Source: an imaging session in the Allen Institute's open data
# Somatostatin cells whose favourite picture depends on where the mouse looks

Somatostatin interneurons are often described as the averagers of the visual cortex: they pool the activity of many excitatory neighbours and return inhibition in proportion. A cell that averaged over a wide area should care little if the eye moved by ten degrees or so. Most of the eight somatostatin cells recorded here, in the primary visual cortex of one mouse, cared a great deal. Seven kept their favourite picture from early to late in the hour, yet six had different favourites when the eye pointed to one side or the other, three of them clearly. One cell's signal to the same picture varied more than eightfold with gaze.

The cells also differed in how they treated the past. One responded three times as strongly when the picture changed, while another nearly ignored a new picture until it was repeated. What most of them shared was a dependence on movement and a preference for one passage of a film.

## The cells and the experiment

From other work, most somatostatin cells inhibit the dendrites of excitatory pyramidal neurons. They prefer large, high-contrast stimuli and are thought to supply the suppression that a stimulus's surroundings exert on its centre. They inhibit, and are inhibited by, interneurons containing vasoactive intestinal peptide, or VIP (Adesnik et al., 2012; Millman et al., 2020).

These eight lay 275 micrometres deep, probably in lower layer 2/3, in an adult male mouse. Their activity was followed for 75 minutes with the calcium indicator GCaMP6f. The mouse was head-fixed on a running disc. For an hour, one of eight natural pictures flashed for a quarter of a second every three quarters of a second, and licking within 0.75 seconds of a change of picture earned water. The pictures were fairly new, having been seen in four earlier sessions. Five minutes of grey screen came before and after the task, and ten showings of a 30-second film ended the session.

The mouse scored at chance. It licked in time after 22 of 213 test changes (10%) and after 4 of 32 sham changes (13%), and it ended 627 of 877 trials by licking early. For about 40 minutes it walked with frequent short stops, and then it alternated between walking and long rests.

It nevertheless reacted to the changes. When walking, it slowed from about 12.5 to 6 centimetres per second within a second of a change, against a fall to 9.5 after comparable repeats. Licks that came just too late were also more common after changes, at 20% against 14%. The session therefore describes cells in an animal that noticed at least some changes but seldom answered in time.

Activity is given as a percentage of resting fluorescence, after removing the glow of the surrounding tissue. "Signal" is the level reached, and "response" is the rise caused by one flash. Resting fluorescence included a large background, so ratios mean more than absolute sizes.

All eight cells responded to the flashes, reaching half their peak in 0.13 to 0.19 seconds. None was excited when a flash was left out, which happened 175 times. All were selective: a typical cell reached more than half its best signal for three or four of the eight pictures, and the cells had five different favourites among them. Three cells recur below. The "selective cell" had the narrowest preference, the "change cell" favoured new pictures, and the "slow starter" favoured repeated ones.

## Gaze shapes how strongly a picture drives a cell

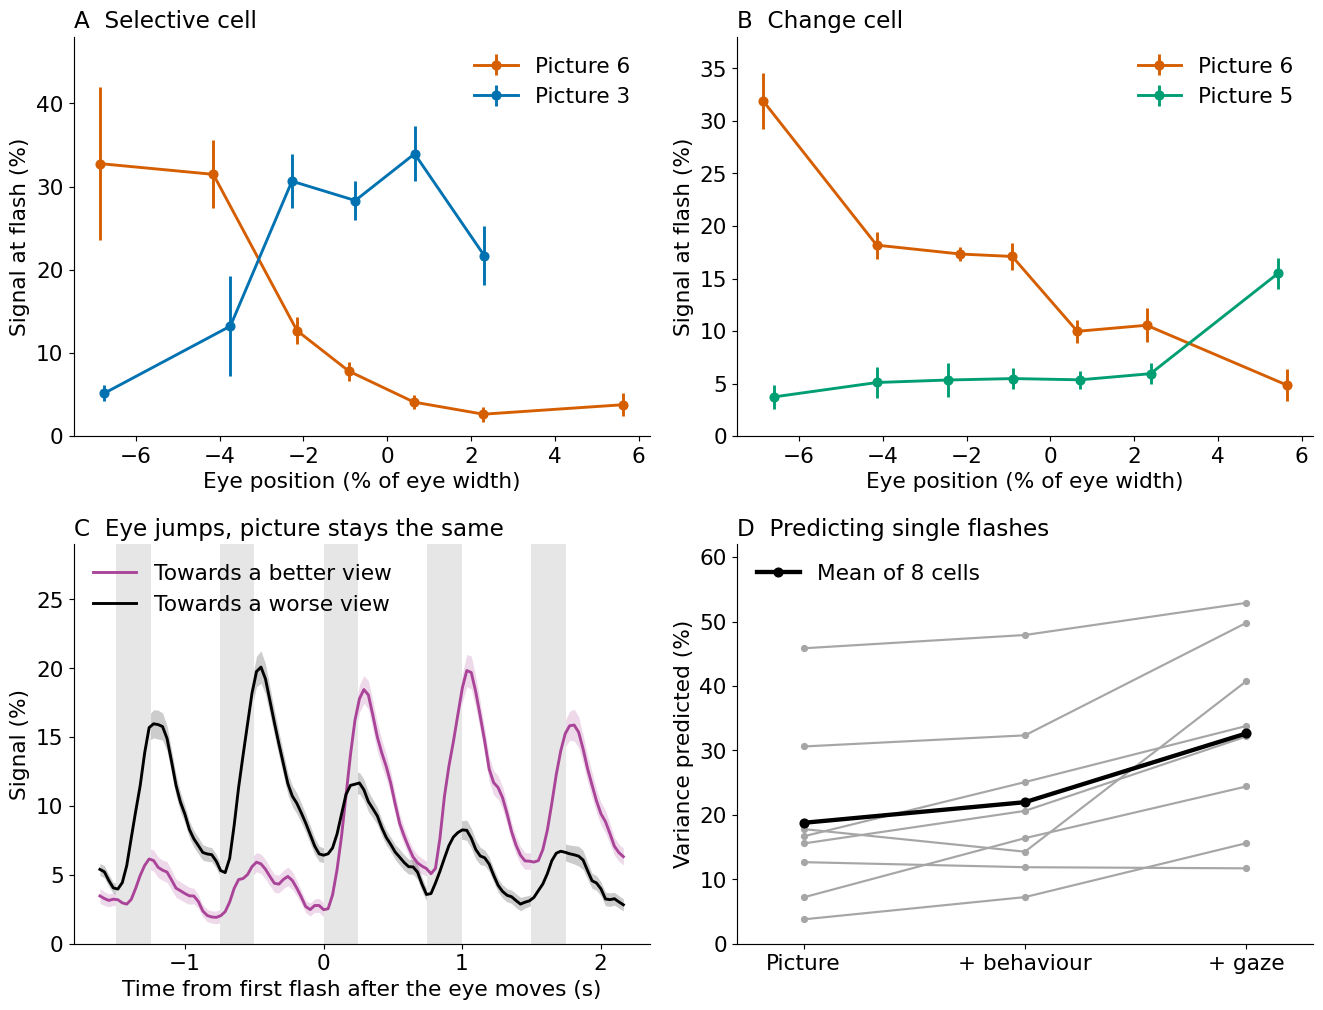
While it walked, the mouse made about 11 rapid eye movements a minute, against about one a minute at rest. Between them the eye held its new position, so the same picture fell on different parts of the retina.

The two clearest examples show how much this mattered. With the eye near its usual position, the selective cell reached a signal of 32% for picture 3 and 7% for picture 6. With the eye turned to one side the order reversed, to 10% and 32%. With the eye turned the other way, picture 6 gave under 4% (panel A). The change cell made a similar exchange between two pictures: across the range of gaze, its signal fell from about 30% to 5% for one and rose from 4% to 15% for the other (panel B).

The effect was immediate. On 237 occasions the eye jumped while the same picture kept flashing, and the cells' behaviour at other times predicted which would gain and which would lose (correlation 0.59 between predicted and observed changes). Where a substantial gain was expected, the signal rose from 5% to 16% on the very next flash. Where a substantial loss was expected, it fell from 18% to 8% within two flashes (panel C).

During walking, the identity of the picture predicted 19% of the variation in a cell's signal, on flashes held back for testing. Speed, pupil size, licking, brain motion, elapsed time and recent picture changes together raised this to 22%. Gaze raised it to 33% (panel D). Seven cells gained more from the true gaze record than from any of 200 time-shifted copies, and the eighth gained almost nothing.

Gaze helped substantially only when it was allowed a different effect for each picture. A single effect common to all pictures added just 1.5 percentage points. That argues against arousal or a mechanical artefact, neither of which should raise one picture's response while lowering another's.

The probable mechanism is simple. Each cell draws its excitation from a limited patch of the visual field, and an eye movement slides different features into that patch. The cells may well pool many neighbours, but those neighbours would view much the same patch, too small to smooth out the layout of a natural scene. A preprint on marmosets similarly attributes much apparent cortical noise to eye movements shifting the retinal image (Ressmeyer et al., 2026). Receptive fields were not mapped here, so this remains an inference.

## Preferences are stable in time

Between the earlier and later halves of the walking periods, seven of the eight cells kept the picture that gave their highest signal, and the eighth swapped two nearly equal ones. A cell's profile across the eight pictures had a median correlation of 0.88 between halves. Judged by the noisier rise on each flash, six of the eight kept their favourite.

Dividing the same flashes by gaze gave a different answer. Between the third with the eye furthest to one side and the third with it furthest to the other, the median correlation was 0.48. Six cells changed favourite, where chance would give about one. The exchange was clear in three of them, while in the other three the leading pictures were nearly tied on one side. These positions were on average 7% of the eye's width apart, or roughly 10 degrees for a typical mouse eye. Two cells kept much the same overall profile even so, with correlations of 0.88 and 0.95.

The likely reading is that the inputs to each cell stayed largely fixed over the hour, while the view changed. A shift in an animal's habits of gaze could therefore be mistaken for plasticity in these cells.

## Movement multiplies the response within about a second

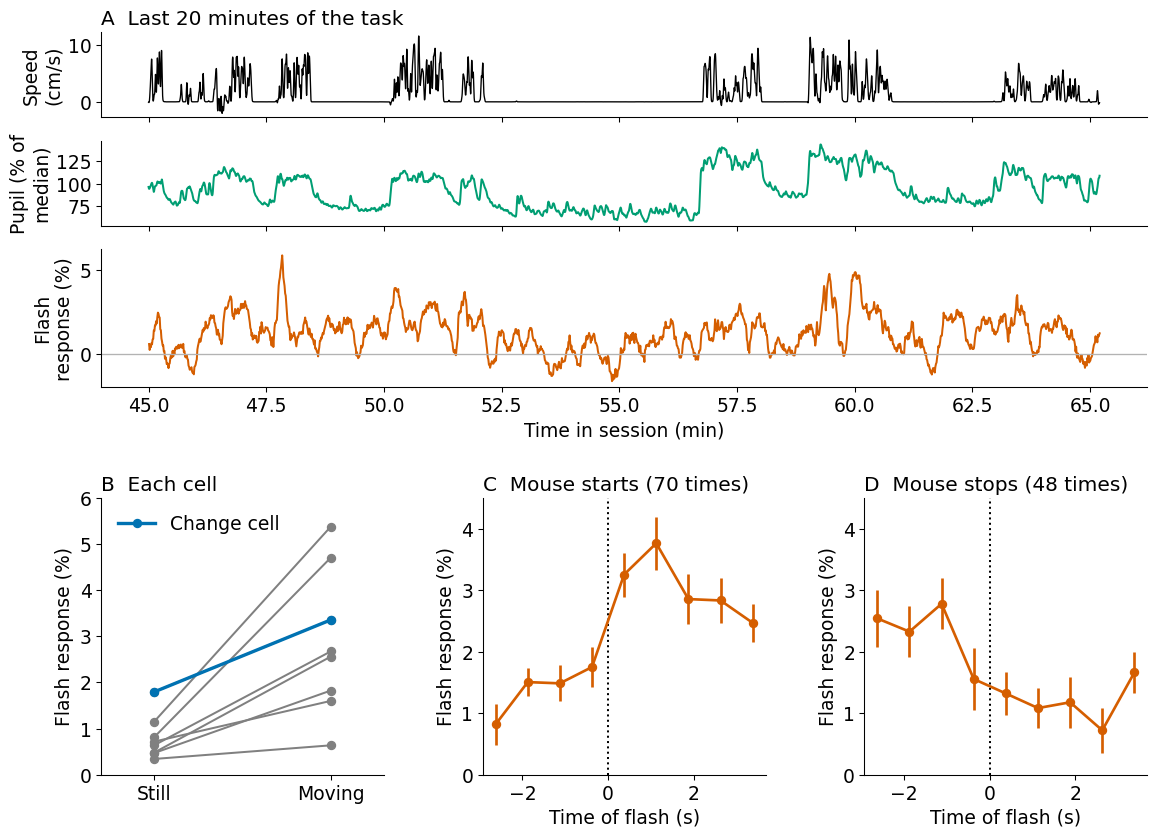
For the same pictures, the average response was 2.8% when the mouse moved and 0.8% when it had been still for at least two seconds. Stillness thus left 28% of the response (95% interval, 23 to 33%). All eight cells changed in this direction, seven of them reliably (panel B). Their combined activity identified the picture on 51% of single flashes during movement and 25% at rest, where chance is 12.5%.

The change was closer to a switch than a speedometer. Creeping at 1 to 3 centimetres per second already gave a response of 2.4%, and speeds above 6 gave about 3%. Across 70 starts, the response rose from 1.5% to 3.5% over the first two flashes. About half of all starts came with an eye jump, and the rise was smaller without one. Across 48 stops the response fell from 2.5% to 1.1%, beginning as the mouse slowed and well before the pupil had finished narrowing, which took three seconds or more (panels C and D).

Rest came mostly late in the session, but a fading signal does not explain the effect. Within the last 20 minutes alone, stillness left 29% of the response (panel A). With gaze matched and recent eye movements excluded it left 27%. The difference also survived when the brain's sideways displacement was matched.

Walking was not the only route to a large response. At a middling pupil size, movement still made a clear difference, 3.0% against 1.2%. But a stationary mouse that was licking, or whose pupil was very wide, had responses of about 2%. The brief stops early in the session also cost less, leaving 47%. The cells seem to follow an active state, of which walking is the clearest sign.

In front of a grey screen, movement raised the average signal by only 0.8 points, against 2.0 during the pictures, and the change cell contributed most of that in the first grey period. Other work finds that locomotion boosts somatostatin cells during visual stimulation far more than in darkness, although there a grey screen served as well as a pattern (Pakan et al., 2016). The boost does not fit the simplest version of the idea that running recruits VIP cells and thereby silences somatostatin cells. Probably the extra excitation from visually driven pyramidal neurons outweighs any extra inhibition.

## Neighbours treat a new picture in opposite ways

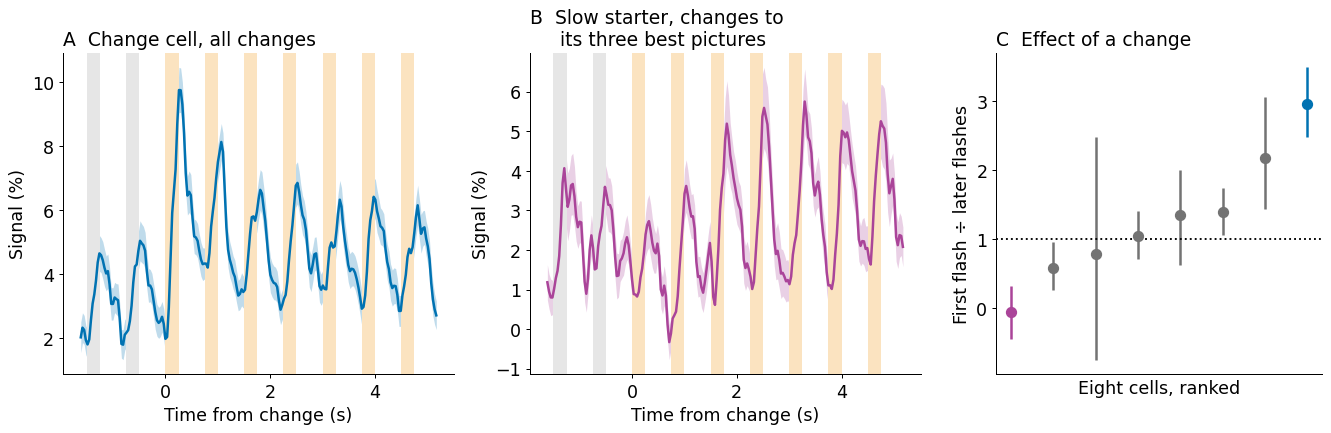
The session contained 218 picture changes, five of them with free water. In the figure, grey bars mark flashes of the old picture and orange bars the new one.

The change cell responded to the first flash of a new picture 3.0 times as strongly as to later flashes of that picture under matched behaviour and gaze (95% interval, 2.5 to 3.6). The excess appeared for all eight pictures, and most of it was gone by the second flash (panel A). A second cell did the same more weakly, with a ratio of 2.2.

The slow starter did the reverse (panel B). During walking, its three best pictures evoked a response of 0.5% on the first flash, 3.0% on the second and 5.0% on the third, which matched its lasting level of 5.1%. It thus took about a second and a half to respond fully to a picture it favoured, although the mouse's slowing may have lowered the second response. Across all changes its first response was indistinguishable from zero, or about a third of normal if the surrounding glow is left in. The other five cells lay between these extremes, with ratios from 0.6 to 1.4 (panel C).

Neither first-flash pattern came from licking, reward or slowing. On the 187 changes with no prompt lick, the ratios were 2.9 for the change cell and zero for the slow starter. On 23 changes through which the mouse kept its pace, they were 2.6 and about zero. The change cell's burst was not detectably larger on the few changes that the mouse answered. A signal that the picture had changed was present in the cortex whether or not the mouse licked in time.

The change cell probably reports recovery from adaptation. A single omitted flash, followed by the same old picture, raised its response 1.8-fold, so a pause alone gave part of the effect. The slow starter leaned the other way after a pause, at about 0.6 of normal, though the evidence for this is weaker.

Other work has found both kinds of behaviour, with 68% of somatostatin cells weakening and 32% strengthening during a sustained stimulus (Heintz et al., 2022). Somatostatin cells in layer 4 also become more active as a stimulus grows familiar over days (Hayden et al., 2021). The slow starter might be driven through synapses that strengthen with use, as pyramidal inputs to these cells often do, or it might be briefly inhibited by VIP cells after a change. Both explanations are guesses. Either way, different cells would supply the inhibition at the start of a scene and once it has settled.

## One passage of film recruits the cells even at rest

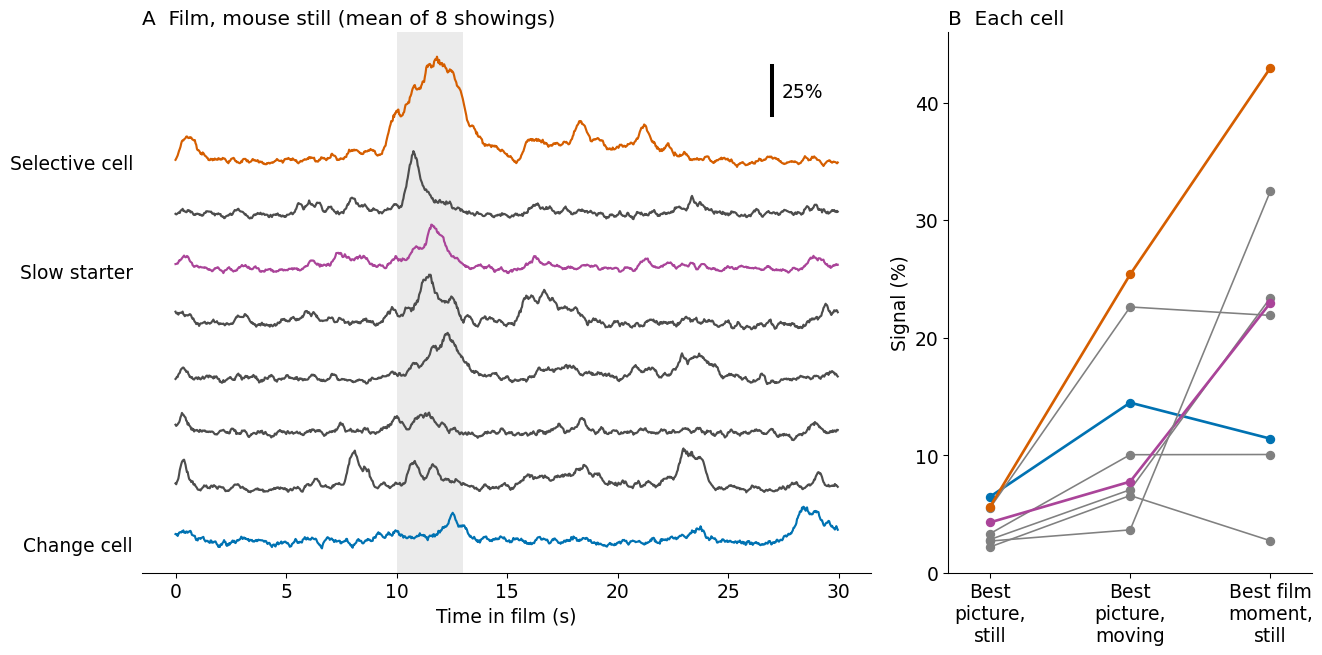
The weak responses at rest did not mean that the cells were switched off. The mouse stayed still through the last eight showings of the film, with a pupil slightly narrower than during its rests in the task. Every cell nevertheless followed the film more repeatably than chance, with correlations between showings of 0.13 to 0.52.

Despite their different tastes in pictures, six of the eight cells peaked within the same stretch, 10.8 to 12.3 seconds into the film (panel A). At its best moment, chosen from other showings, the median cell reached a signal of 22%. Its best picture gave 4% at rest and 9% during movement. The film's lead over pictures seen during movement came from four cells, while the other four did no better with the film (panel B). The cell least responsive to pictures, which averaged under 4% for its favourite, reached 32% in the film. The task alone would have made it look almost silent.

The passage's effect tended to rise and fall across cells together, from a mean of 4% on one still showing to 20% on another. Gaze may again be responsible, since the size of the effect followed eye position (correlation 0.8, over only eight showings). It reached 33% and 44% on the first two showings, when the mouse was moving, although freshness and gaze could also explain those.

A plausible guess is that this passage contains sustained, widespread contrast or motion, which drives many pyramidal neurons at once. The film's frames were not available to check this. Calcium also accumulates during sustained firing, so the film's advantage in spike rate is probably smaller than its advantage in fluorescence.

## Shared fluctuations are modest and depend on the picture

During walking, the flash-to-flash fluctuations in the cells' signals had an average pairwise correlation of 0.13, where chance was within 0.01 of zero. Counting only the rise on each flash, it was 0.07. The strongest pair of signals reached 0.28. The cells formed no sharply separate groups, and closer pairs were not reliably more alike.

How strongly two cells fluctuated together depended on what was on the screen. The most extreme pair had a correlation of 0.40 for two of the pictures and −0.16 for another. Such differences recurred in independent halves of the data (correlation about 0.6). The cells' dependence on gaze partly predicted them (0.4 to 0.5), as did, more weakly, how well a picture drove both cells (0.3). Two cells probably appear coupled in part because the same eye movement brings both a better view.

Gaze did not explain the average coupling, however, which was still 0.12 after allowing for gaze and behaviour. That remainder probably reflects common input from the local network, though some shared optical signal cannot be excluded.

## The change cell may be a different kind of neuron

The change cell was unusual in several other ways. It kept 53% of its picture response at rest, whereas the other seven together kept 24%, although two weakly responding cells among them also kept about half. When the mouse set off in front of a grey screen, its signal rose by 4 to 5 points, and no other cell's rose by more than about 2. Nearly half of that rise followed the displacement of the brain and may be optical.

It peaked near the end of the film, and its time course through the film correlated at only 0.23 with the others', against 0.52 among them. Its largest signal of the session, 80%, came within a second of the screen apparently going dark after the film, while the other seven stayed quiet. That happened only once, and the brain jolted at the same moment, as it does when the mouse moves, so darkness need not have been the cause.

This cell may respond to transitions of several kinds. Somatostatin cells comprise many subtypes (Hostetler et al., 2023), and the mouse line used here is also known to label some fast-spiking interneurons (Hu et al., 2013). The change cell could belong to a distinct subtype, be one of those, or simply lie at one end of a continuum. Calcium signals cannot decide.

Eight cells in one mouse cannot show how common any of these behaviours is, or whether they depend on how new the pictures were. They do show that somatostatin cells in one small patch of cortex need not carry a single pooled signal. Movement raised their responses together, while the view and the last second or two of stimulation shaped which of them responded.

